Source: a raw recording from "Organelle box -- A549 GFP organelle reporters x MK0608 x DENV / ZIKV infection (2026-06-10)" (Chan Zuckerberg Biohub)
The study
Live A549 human lung adenocarcinoma cells carry one GFP organelle marker and one mCherry virus reporter. Wells are uninfected or infected with the virus matching the reporter, and receive MK-0608, a chemical inhibitor of viral genome replication, or its solvent DMSO.

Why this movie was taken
It is one of 16 fields of the dengue plus 30 µM MK-0608 well. With this marker the archive also has dengue plus DMSO, and uninfected cells with either MK-0608 or DMSO. Top left: GFP-SEC61B (endoplasmic reticulum), maximum projection that may not span the whole cell depth. Top right: label-free phase, one plane. Bottom left: mCherry pAL40, the dengue sensor. Bottom right: merge, GFP green, sensor magenta. From general knowledge, not the record, such sensors are anchored in the endoplasmic reticulum and enter the nucleus once the viral protease cuts them. Four frames, at 0, 6, 12 and 18 h after the first; filming began a few hours after virus was added, dose not given. 0.352 µm per pixel. Fluorescence is reduced in size, with gamma 0.7 and fixed contrast; the brightest parts can saturate. Bleaching, drift and focus are uncorrected. Cells can move, divide or detach unseen between frames; fields may overlap and are not independent replicates.

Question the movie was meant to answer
With virus and MK-0608 present, do the sensor's location, the endoplasmic reticulum marker and the cells change over 18 h, and if so how and in which cells?

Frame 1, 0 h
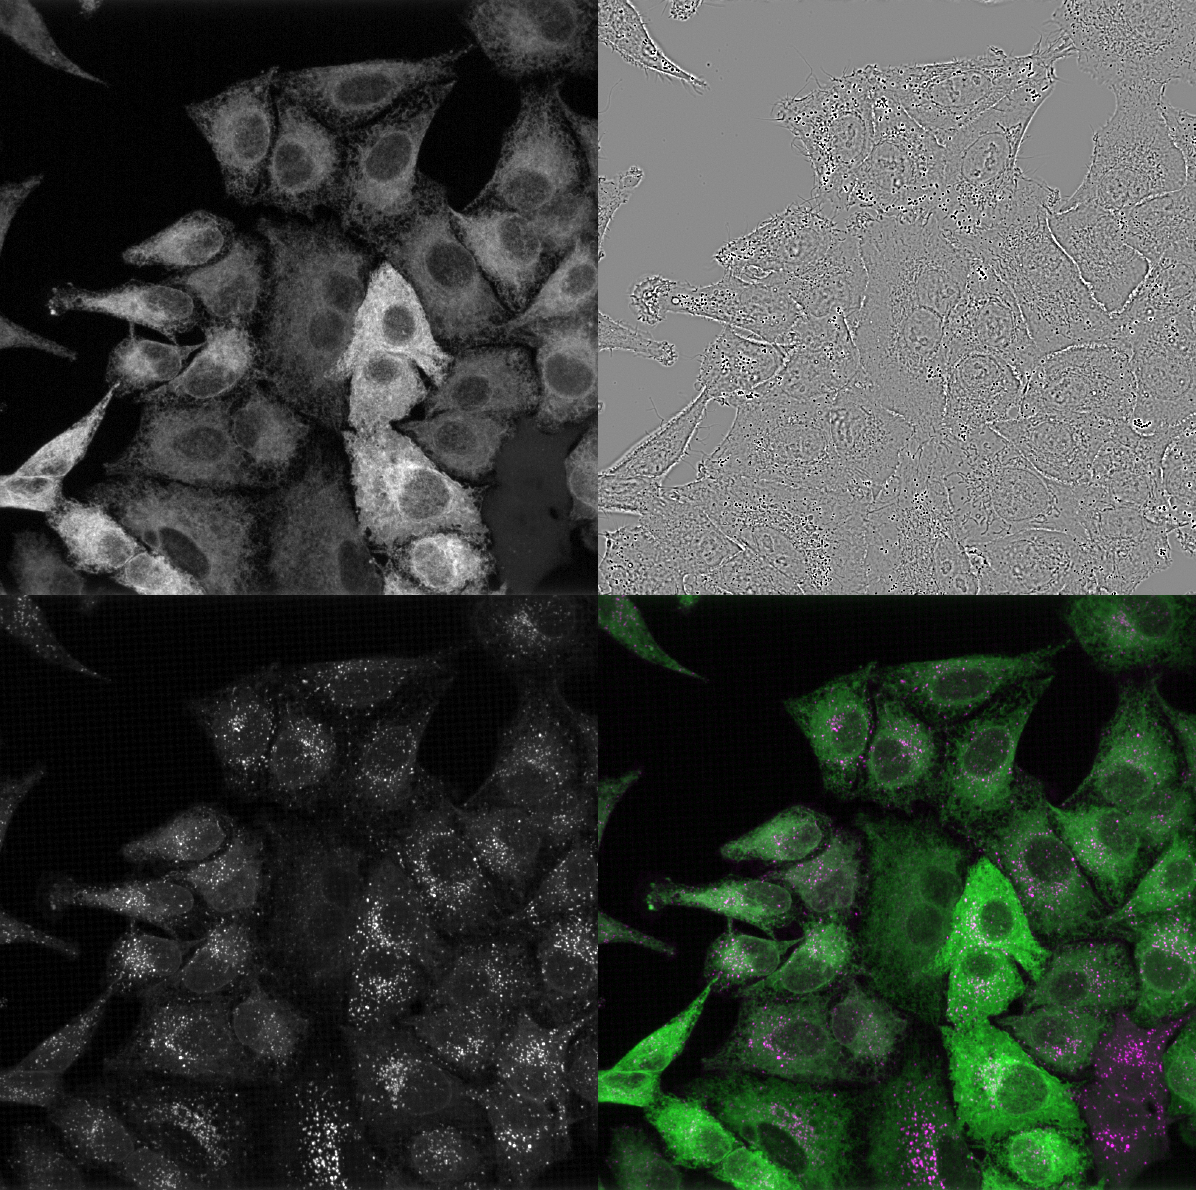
These A549 cells report dengue infection through their endoplasmic reticulum (ER). Dengue RNA is normally translated on ER membranes into a polyprotein, which the viral NS2B-NS3 protease helps cut, and NS5 then copies the genome on remodelled ER. MK-0608, an adenosine analogue, should stop that copying. Incoming genomes could still make a little protease, so the test is whether enough accumulates to release mCherry from its ER anchor into nuclei, and whether the ER reorganises.

At this start, no cell shows a clear nuclear sensor signal: nuclei are as dim as, or dimmer than, the surrounding cytoplasm, so the sensor looks largely uncut. Faint sensor signal follows the cytoplasm and some nuclear rims, as an ER-anchored protein would. Its brightest signal is in puncta, often clustered beside the nucleus, probably lysosomes or other compartments holding degraded or aggregated sensor. A cell nearly lacking SEC61B has them too, so they are not GFP bleed-through.

SEC61B marks nuclear envelopes and a network reaching the cell edges, without an obvious perinuclear mass. Its level differs greatly between neighbours, probably reflecting unequal expression. The cells are spread and attached, one large cell apparently binucleate. This fits either early infection or no infection; the frame cannot say which cells took up virus.

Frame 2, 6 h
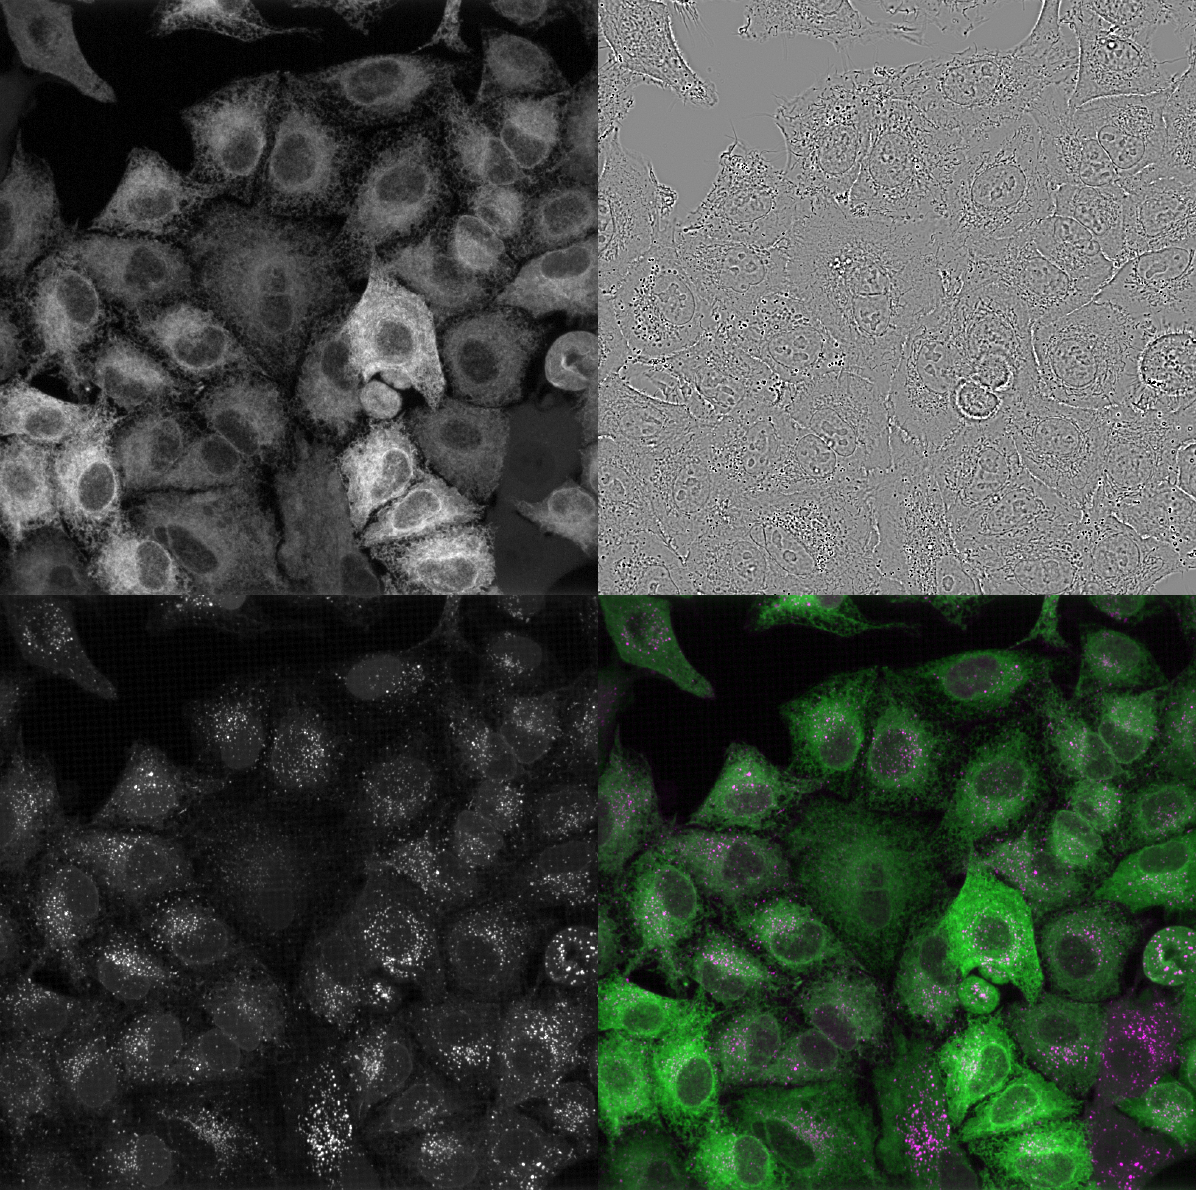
The dengue protease is probably starting to free sensor, but in very few cells. The elongated cell at the upper edge of the main group now has an evenly filled nucleus at about 2.5 times its cytoplasm, and a cell at the edge of the view also has a clear one. Elsewhere nuclei and cytoplasm are about equal, which ER above and below a flattened nucleus or overlying puncta can produce. Uninfected cells with MK-0608 show no evenly filled nuclei at this time, so the drug alone does not explain the two. In dengue plus DMSO, most nuclei of a compared field are already positive, so release is later here, as expected if MK-0608 limits the genome copies that supply protease; unequal dose or crowding could add to that. The brightest mCherry remains in puncta, which uninfected cells also have.

SEC61B still marks nuclear rims and a peripheral network, without consistent collapse. In the dengue plus DMSO field some cells already hold an intense ER mass beside the nucleus.

Cells have spread into the gap, and they divide. One rounded cell near the edge excludes SEC61B from a central band, probably around mitotic chromosomes. In place of one of two strongly SEC61B-positive neighbours there are now two rounded, touching bodies, crisply outlined in phase and still SEC61B-positive: probably that cell's daughters at the end of division.

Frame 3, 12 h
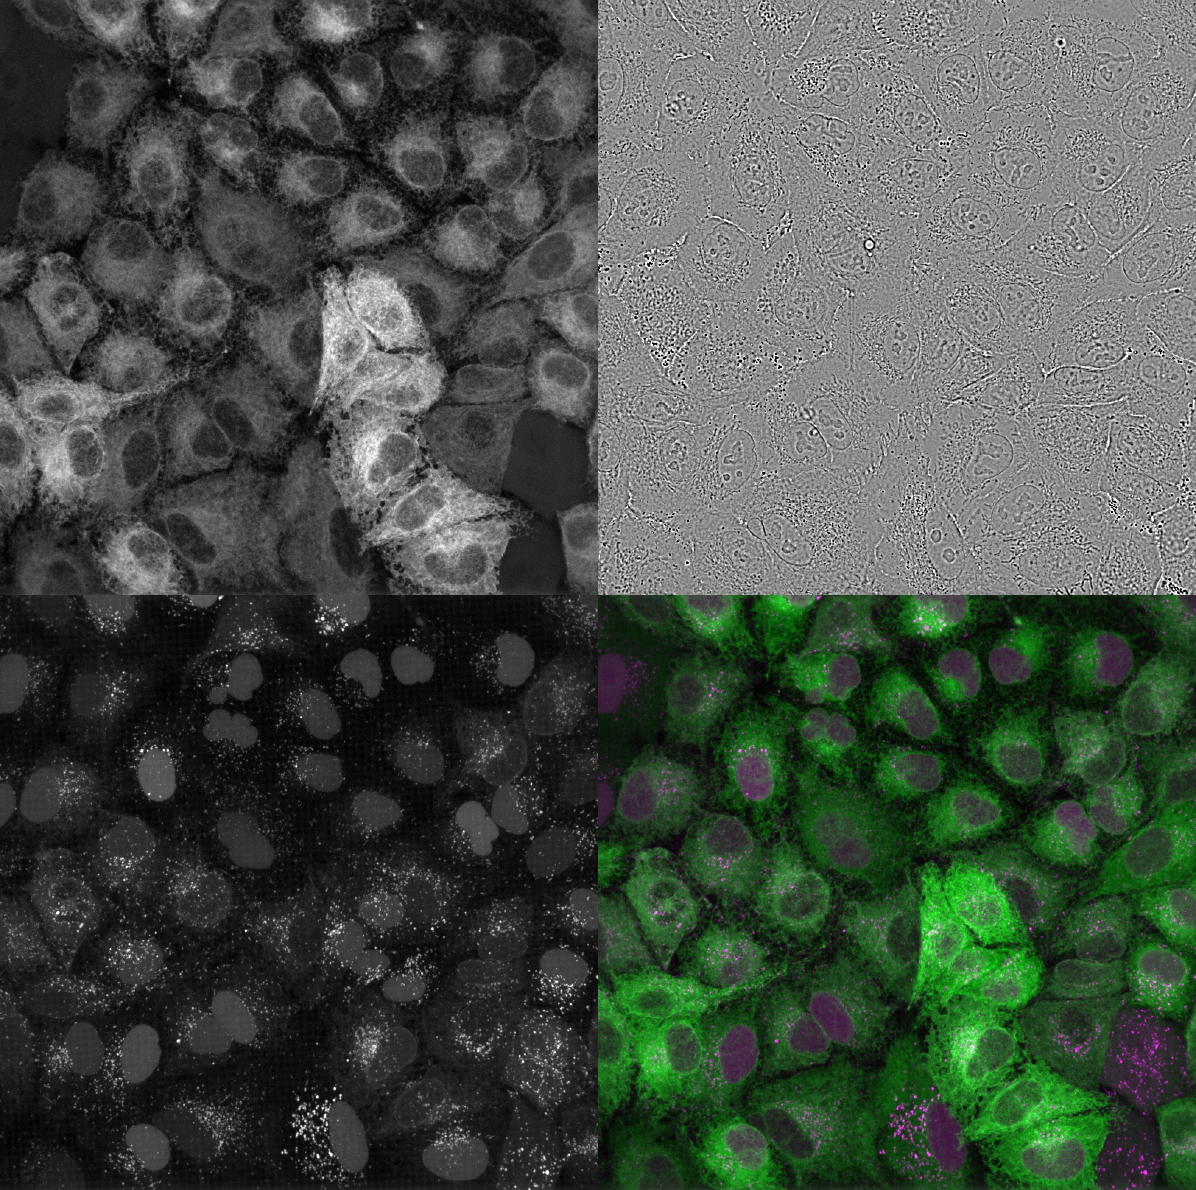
The sensor is now being released in many cells: mCherry fills about three in five nuclei evenly, at more than twice their cytoplasm. The cell with the densest puncta and the cell or pair with two touching nuclei both stayed in place and went from faint to clear nuclear signal. This fits accumulating NS2B-NS3 despite MK-0608. Uninfected cells with the drug do not fill their nuclei, so virus is needed. Incomplete inhibition is plausible, since this nucleoside half-inhibits several flaviviruses at about 5 to 15 µM (PMC4862633); translation of incoming genomes could add to it. In a dengue plus DMSO field nearly all nuclei are positive by now. Other nuclei here remain dark, including in one SEC61B-poor cell, while another SEC61B-poor cell is positive, so infection or its timing probably varies.

In several sensor-positive cells that now fill the former gap, SEC61B is somewhat concentrated beside an indented or lobed nucleus. Crowded uninfected cells show similar nuclei with mild ER concentration, so this is weak evidence of dengue remodelling; the dense ER masses common with dengue plus DMSO are largely absent.

Cells remain attached and keep dividing. Four strongly SEC61B-positive cells occupy the site of the rounded pair and its neighbour, as expected if the daughters spread out. To one side, a cell without a nuclear rim and with SEC61B threads among dark patches is probably in mitosis, when nuclear sensor cannot be judged.

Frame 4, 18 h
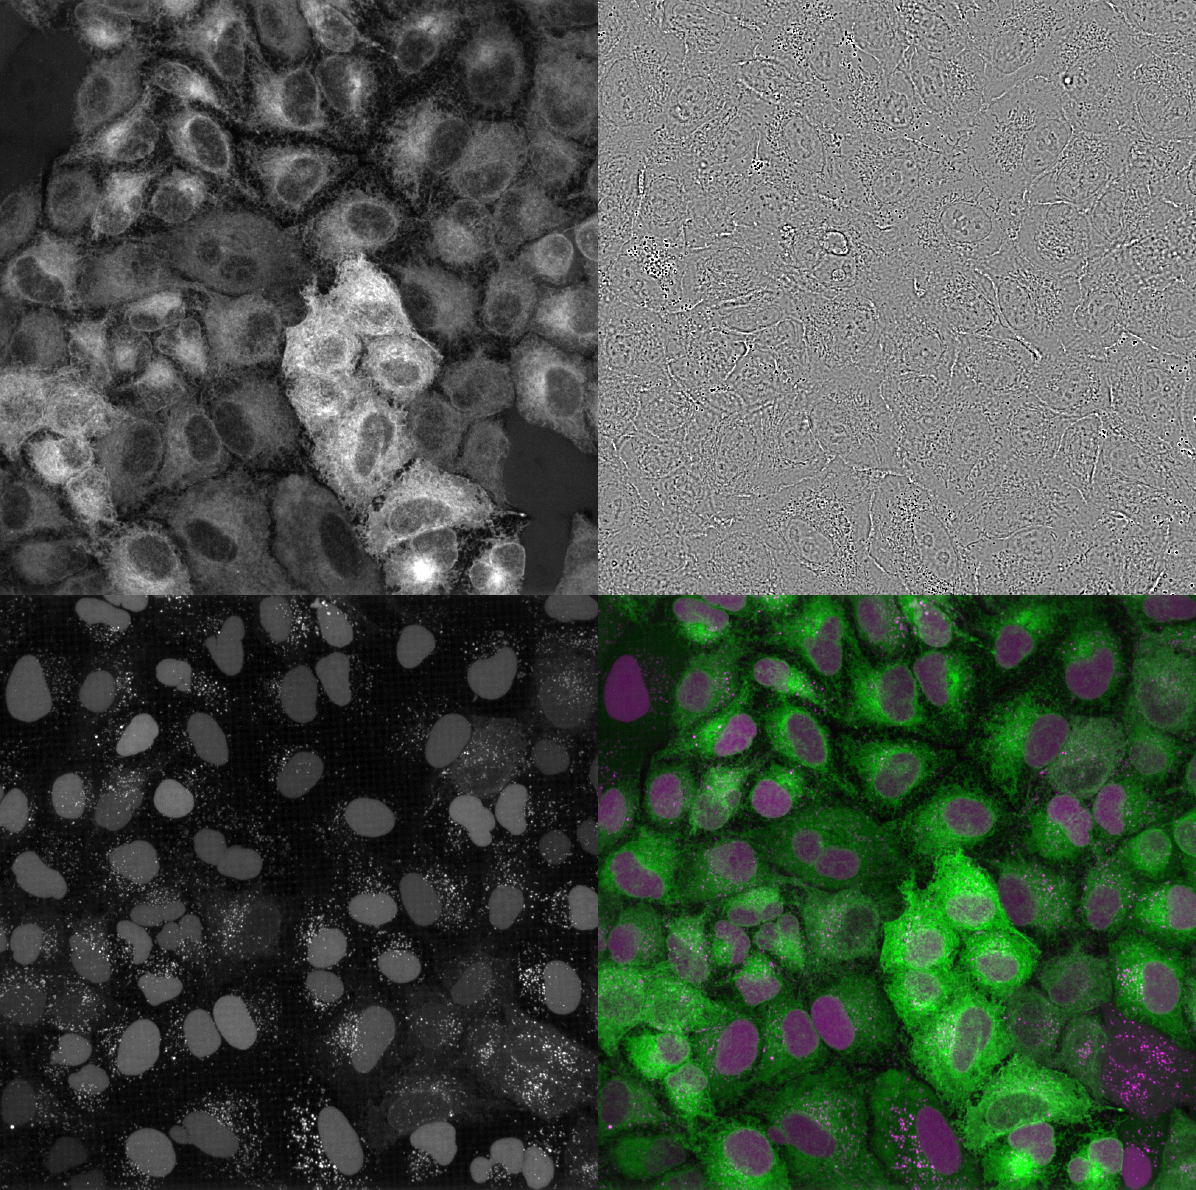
The sensor has now been released in most of these A549 cells: nearly nine in ten nuclei exceed twice their cytoplasm. The upper strongly SEC61B-positive cells, already positive at 12 h, have brightened, and one cell below them has switched from even to clearly nuclear; both touching nuclei have brightened. Positive cells keep less than half the cytoplasmic haze of the few negative ones, so existing sensor is probably moving from ER to nucleus. This fits continuing NS2B-NS3 activity, since uninfected cells with the same drug stay negative. A dengue plus DMSO field had reached this state by about 12 h, so MK-0608 probably delayed release by several hours without preventing it.

ER remodelling is more selective. Two compact cells at the lower end of the strongly SEC61B-positive chain, where one larger sensor-positive cell lay at 12 h and so probably its daughters, hold an intense SEC61B mass against an indented or fragmented nucleus. A tight cluster of small cells with lobed nuclei shows weaker versions. The dense-puncta cell and the touching-nuclei pair keep spread ER. Such masses fill much of the dengue plus DMSO field, so most cells here have released sensor with far less ER compaction; small size after division and local thickness could explain part of what remains.

Cells remain attached and have become crowded, without widespread death; persistently dark nuclei suggest no or later infection.

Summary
Dengue makes its polyprotein on endoplasmic reticulum (ER) membranes. Its NS2B-NS3 protease should cut the sensor there, freeing mCherry to enter the nucleus; MK-0608 should limit the genome copies that supply more protease.

At 0 h nuclei were no brighter than cytoplasm, so the sensor looked uncut. At 6 h one or two nuclei were clearly filled. By 12 h about three in five exceeded twice their cytoplasm, and by 18 h nearly nine in ten. Cytoplasmic haze was low in positive cells but persisted in negative ones, which fits relocation of existing sensor. Timing varied between cells, as unequal infection would predict.

SEC61B continued to mark nuclear rims and a peripheral network. From 12 h some crowded, sensor-positive cells concentrated it beside indented nuclei, most strongly in two compact cells at 18 h. Others kept spread ER. Cells moved, divided and closed the gap without widespread death.

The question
Largely answered for the sensor. mCherry becomes nuclear in many cells between 6 and 12 h and in most by 18 h, while a minority stay dark. Uninfected fields, with MK-0608 or DMSO, never fill their nuclei, so this needs virus and fits dengue protease activity. In a dengue plus DMSO field most nuclei are positive by 6 h and nearly all by 12 h, so MK-0608 probably delays release by roughly 6 h; two other fields of the drug well also turn mostly positive late. Incomplete inhibition is likely, and translation of incoming genomes may contribute.

ER compaction separates the conditions more: intense ER masses are common with dengue plus DMSO but rare here. Mild concentration beside lobed nuclei also occurs in crowded uninfected cells, so only the strongest masses suggest infection, and recent division may contribute. In another dengue reporter, perinuclear ER signal rose with nuclear sensor (PMC9640912). Here most cells release sensor with little compaction, perhaps because cutting needs less viral protein. Single wells per condition, unequal crowding and unknown dose limit the comparison.

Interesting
1. Lobed or clustered small nuclei become conspicuous at 12 and 18 h, including a tight group left of centre. Uninfected cells with either MK-0608 or DMSO show them too, so neither virus nor drug is required; crowding, faulty division or the cell line itself could explain them. Whether infection makes them commoner is untested; DNA and lamin staining with frequent imaging would help.

2. Sensor puncta persist beside nuclei filled with mCherry, most clearly in the dense-puncta cell, and also occur in uninfected cells. They may be a lysosomal or aggregated pool the protease cannot reach. Persistence is clear, identity is a guess; LAMP1 staining and blotting for cut sensor would test it.

3. SEC61B level does not predict release. The brightest fifth of cells and the rest have similar nuclear sensor, with no correlation at 12 or 18 h; one cell in the lower strongly positive chain stays dark, and SEC61B-poor cells go both ways. Unequal virus uptake is a simpler guess. Lineage tracking and viral RNA staining would test it.

